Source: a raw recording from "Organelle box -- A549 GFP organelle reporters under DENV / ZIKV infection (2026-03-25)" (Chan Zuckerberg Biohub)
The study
Live A549 human lung adenocarcinoma cells, each well carrying one GFP-tagged organelle marker (NPM1, H2BC21, ACTB, SLC3A2 or G3BP1), were imaged in 3D every 6 h on a spinning-disk confocal in two uninfected replicate wells, one Dengue-infected well and one Zika-infected well.

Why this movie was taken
It is one field of uninfected control well A1, part of a systematic collection for comparison with infected wells; it was not chosen for any event. Left panel: GFP-tagged NPM1, a marker for the nucleolus, in grey (maximum projection that may not span the cells' whole depth; gamma 0.7, fixed contrast, brightest parts can saturate). Right panel: label-free phase of the same field, one plane, reconstructed from brightfield. Scale 0.353 µm per pixel. Only 4 frames, at 0, 6, 12 and 18 h after the first frame, so cells can move, divide or detach unseen between frames. No correction for bleaching, drift or focus was added. Fields of one well may overlap and are not independent replicates.

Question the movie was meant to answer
Without virus, what do NPM1-GFP distribution and brightness, nuclear shape, and cell number and appearance look like over 18 h, and does any of it change?

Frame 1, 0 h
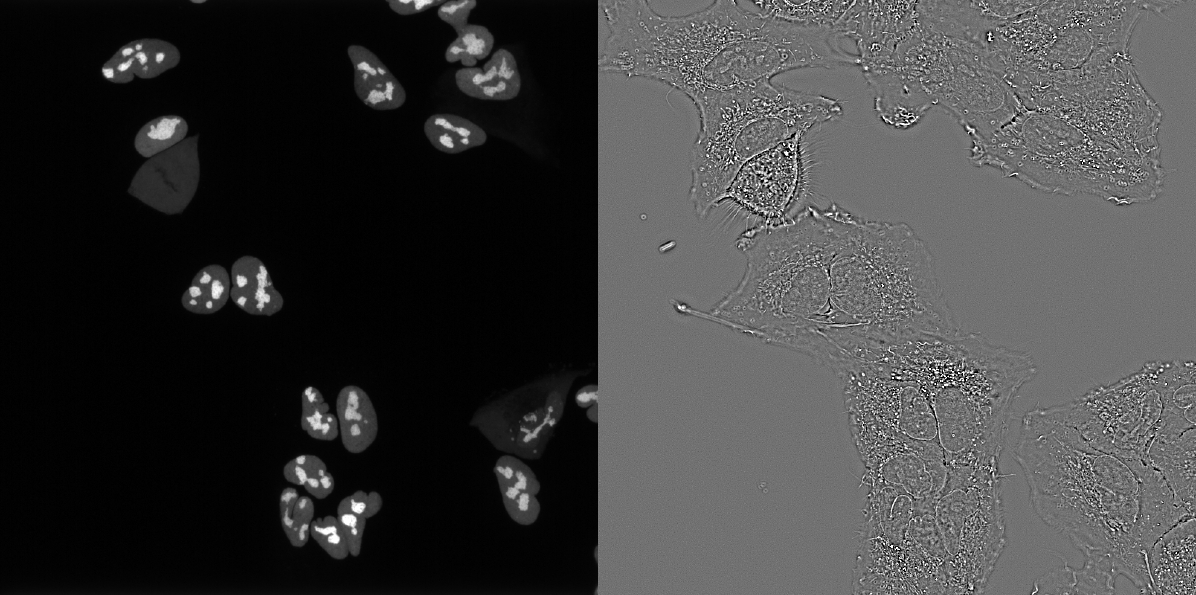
These A549 cells are proliferating epithelial-like tumour cells, and NPM1-GFP reports how each one organises its ribosome factories. NPM1 is known to concentrate in the granular outer region of the nucleolus, where pre-ribosomal particles mature. It also exchanges with the nucleoplasm, so its distribution is sensitive to rRNA synthesis, stress and cell cycle stage. This uninfected field tests how much those features, nuclear shape and cell number vary without virus.

Most of the roughly twenty cells are in interphase: NPM1 fills one to several compact or branched nucleoli, about five times brighter than the nucleoplasmic pool, with almost none in the cytoplasm. The cells spread in flat, contacting islands with open substrate between them, and several nuclei are lobed or indented.

One cell is in mitosis, apparently metaphase. Its nucleoli are gone and NPM1 is spread throughout the cell, leaving a narrow dark bar where the aligned chromosomes exclude it. Phase shows its body drawn in, still tethered by retraction fibres. Two other cells have NPM1 in the cytoplasm. Toward the lower right, a flat cell has a depleted nucleoplasm, thin branched nucleolar strands and a clear cytoplasmic pool; it may be dismantling its nucleoli for mitosis, rebuilding them afterwards, or leaking through a ruptured nuclear envelope. At upper right the haze is fainter and surrounds a lobed nucleus whose nucleoli and nucleoplasm are normal, which fits a brief leak better than mitosis.

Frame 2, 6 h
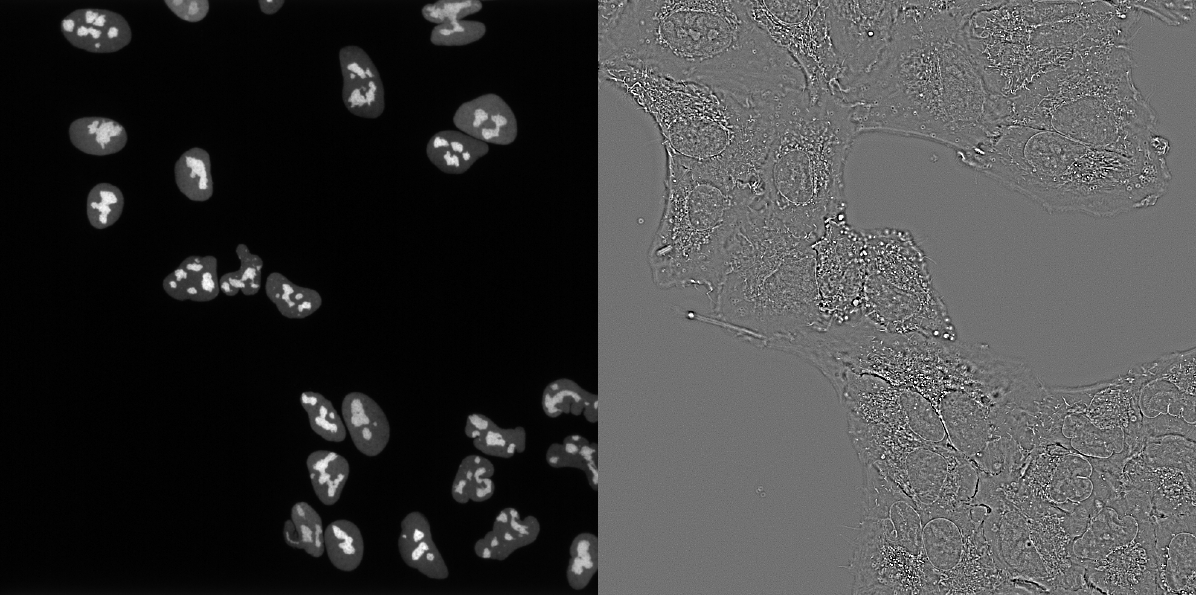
The metaphase cell has probably completed division and rebuilt its nucleoli: two nuclei of ordinary size (about 160 and 190 µm²), each with one large, branched NPM1 mass and matching nucleoplasmic brightness, now lie apart near its former position. In other human cells, nucleoli reform within a couple of hours of anaphase as rRNA synthesis resumes and prenucleolar material fuses, so 6 h is ample time.

A second division probably occurred unseen in the central pair. One nucleus keeps its set of about five separate nucleoli, while its neighbour seems replaced by two nuclei with fine NPM1 specks between larger nucleoli. The compact, granular, adjoining cells in phase fit recent daughters still respreading.

The lower-right cell with cytoplasmic NPM1 is no longer evident. Lobed nuclei near its position fit the mitotic-entry reading, but identity is uncertain. The upper-right cell has cleared its haze and still has one large nucleus, now smoother, so cytoplasmic NPM1 there did not lead to division. A transient envelope rupture, repaired within tens of minutes in mouse fibroblasts [PMC13761373], could explain it.

Most interphase brightness is unchanged. One nucleus cut by the upper edge differs: its nucleoplasm is nearly twice as bright as usual and its visible nucleoli are dim. About 25 nuclei are visible, reflecting division plus migration, and the lower islands have spread into contact.

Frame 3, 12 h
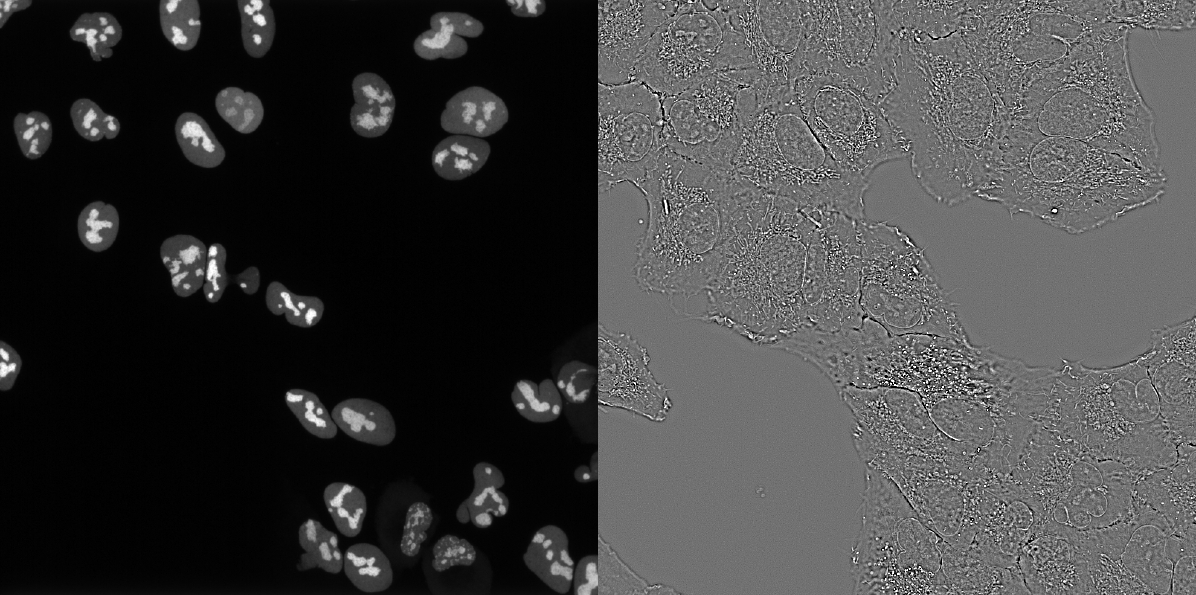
Proliferation continues, and this frame catches a division just finished. Low in the field, two small nuclei of equal size (about 120 µm²) and equal NPM1 content hold it as many fine grains between small nucleoli, with a faint cytoplasmic haze around each. They are probably early G1 sisters still importing NPM1 and fusing prenucleolar material, born from the nucleus with several compact nucleoli that stood there at 6 h. At the right edge, another cell shows cytoplasmic NPM1 around thin, peripheral nucleolar strands. It may be entering mitosis, but the 0 h upper-right cell showed that haze alone does not prove this; envelope leakage is an alternative, and the edge cuts the cell off.

The fine specks in the proposed central daughters have largely gone, supporting postmitotic maturation. The misshapen one is now a narrow nucleus joined by a faint strand to a small lobe with its own nucleolus. A chromatin bridge or squeezing by neighbours could explain this; neither is shown.

Roughly 30 nuclei are visible, through division and migration into the field. One upper nucleus has dim nucleoli, about 60% of the usual brightness, and a nucleoplasm half again as bright as usual, while its total NPM1 is ordinary. That points to redistribution rather than low expression. It may be the similar nucleus seen at the upper edge at 6 h, moved inward. Most interphase cells keep their NPM1 pattern and brightness. The central cells have spread flatter.

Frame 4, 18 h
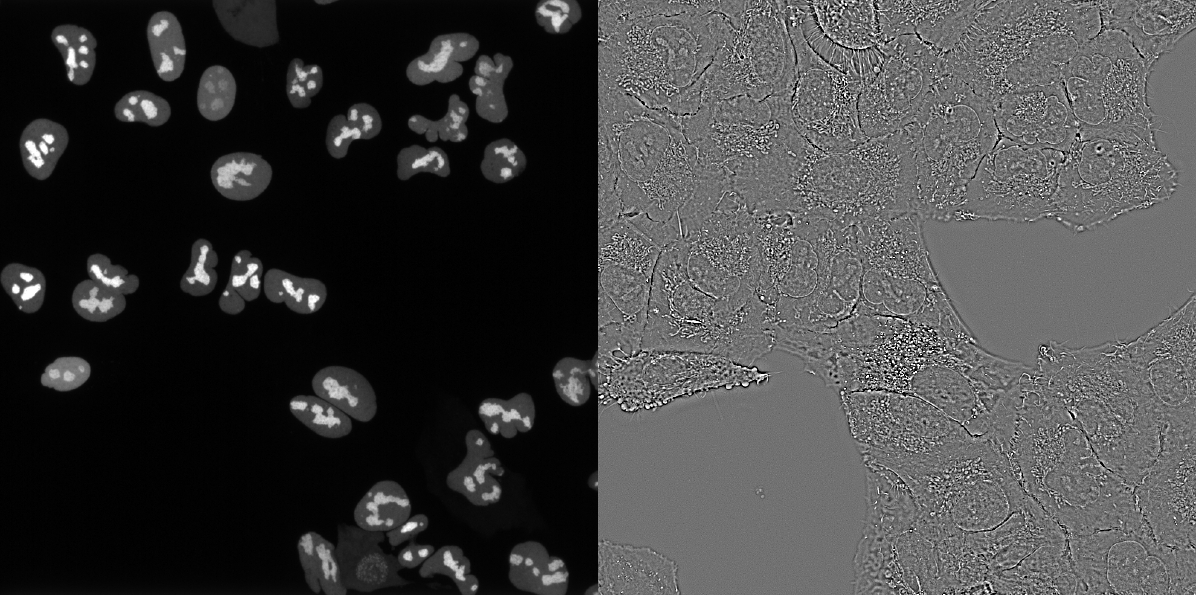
The uninfected culture keeps dividing, reaching roughly 35 visible nuclei through division and migration. A new mitotic cell sits at the upper edge: NPM1 is dispersed without nucleoli, and the rounded body is held by retraction fibres. Low in the field, another cell has a small nucleus, about 11 µm across, with dim, fine-grained NPM1 and a cytoplasm half as bright. Its size favours rebuilding after division, though no sister is visible. The grainy sisters seen nearby at 12 h have probably matured: one lobed nucleus and a pair of small bodies joined by a faint strand, each now with compact nucleoli, stand close by. The joined pair together holds about as much NPM1 as one daughter, so it may be a single pinched nucleus.

At upper right, two large nuclei are replaced by four smaller ones, several strongly lobed, in four separate cells. Two match the brighter nucleoplasm of one predecessor and two the dimmer one of the other, supporting two unseen divisions.

The small central lobe, with its own nucleolus, now abuts a nucleus. A persistently deformed nucleus fits better than a bridge between separating daughters, though tracking is uncertain. A faint haze surrounds one lobed nucleus at lower right that kept its nucleoli and did not divide, again suggesting leakage.

The upper nucleus with dim nucleoli persists. An elongated, blebbing, contracted cell at left differs: its nucleoli are near normal but its nucleoplasm is twice as bright. Nucleolar NPM1 loss under reduced rRNA synthesis or stress could explain the first; the second could also reflect a compacted nucleus. Most interphase cells show no such shift, so control variation is mainly cell cycle and cell-to-cell.

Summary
These A549 cells cycle while keeping NPM1 mainly in nucleoli, where ribosome precursors mature, above a weaker nucleoplasmic pool. They lose that organisation at mitosis and regain it afterwards. At 0 h a metaphase cell had NPM1 dispersed around a dark chromosome bar, and by 6 h two nuclei with compact nucleoli lay near its place. A central division probably also occurred unseen by 6 h. At 12 h two equal nuclei low in the field held NPM1 as fine grains with cytoplasmic haze, probably sisters rebuilding nucleoli. By 18 h two large nuclei at upper right had probably divided: four smaller nuclei match them in two pairs by nucleoplasmic brightness. Another mitotic cell sat at the upper edge, and a low cell with a small, grainy nucleus was probably rebuilding after division, though entry cannot be excluded.

Cytoplasmic NPM1 is not by itself a sign of mitosis. The hazy upper-right cell at 0 h was undivided and haze-free at 6 h, and a lobed, undivided nucleus had haze at 18 h.

Visible nuclei rose from about 20 to 35 through division and migration, and the islands spread and merged.

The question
The movie answers partly. All four frames show interphase NPM1 concentrated in compact or branched nucleoli. Median nucleolar and nucleoplasmic brightness stayed within about 6% across the frames, although the same measure readily picks out single redistributed nuclei. Cell-cycle redistribution is clearest at 0, 12 and 18 h. Nuclear shape ranges from oval to strongly lobed; clearly indented outlines made up about a fifth at 0 and 6 h, a tenth at 12 h and a third at 18 h, with too few nuclei to call a trend. Cell number rises and phase shows spread cells without widespread rounding or death. Six-hour gaps, migration, maximum projection and one field prevent division rates, reliable lineages or fine brightness comparisons, and the movie alone cannot show differences from infected wells.

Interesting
1. Dim nucleoli with bright nucleoplasm appear in a nucleus at the upper edge at 6 h and an upper nucleus at 12 and 18 h, perhaps the same one. Its ordinary total NPM1 argues for redistribution rather than low expression. Similar nuclei occur in another uninfected well, so this is part of control variation. Stress can release NPM1 into the nucleoplasm [PMC5133708]; late G2 or a stable cell-to-cell difference could also explain it. The contracted cell at left (18 h) has bright nucleoplasm but near-normal nucleoli. EU labelling of nascent RNA, with p53 and fibrillarin staining, would test the cause.

2. Small nuclear bodies carry their own NPM1 foci: the central lobe at 12 and 18 h, and two adjacent bodies low in the field at 18 h. Faint strands join the lobe to its nucleus at 12 h and the two low bodies to each other, favouring pinched, multilobed nuclei over free micronuclei. Confidence is moderate. DNA and lamin staining in 3D, with rDNA FISH, would distinguish these.

3. Several probable daughters have strongly lobed nuclei (6 h lower right, 18 h upper right), suggesting that irregular nuclear reassembly or crowding shapes them. Faint cytoplasmic NPM1 around two lobed, undivided nuclei raises the possibility of envelope rupture. Confidence is low because divisions and leaks went unseen. Imaging H2B, lamin and a nuclear import reporter every few minutes at different densities would separate these.

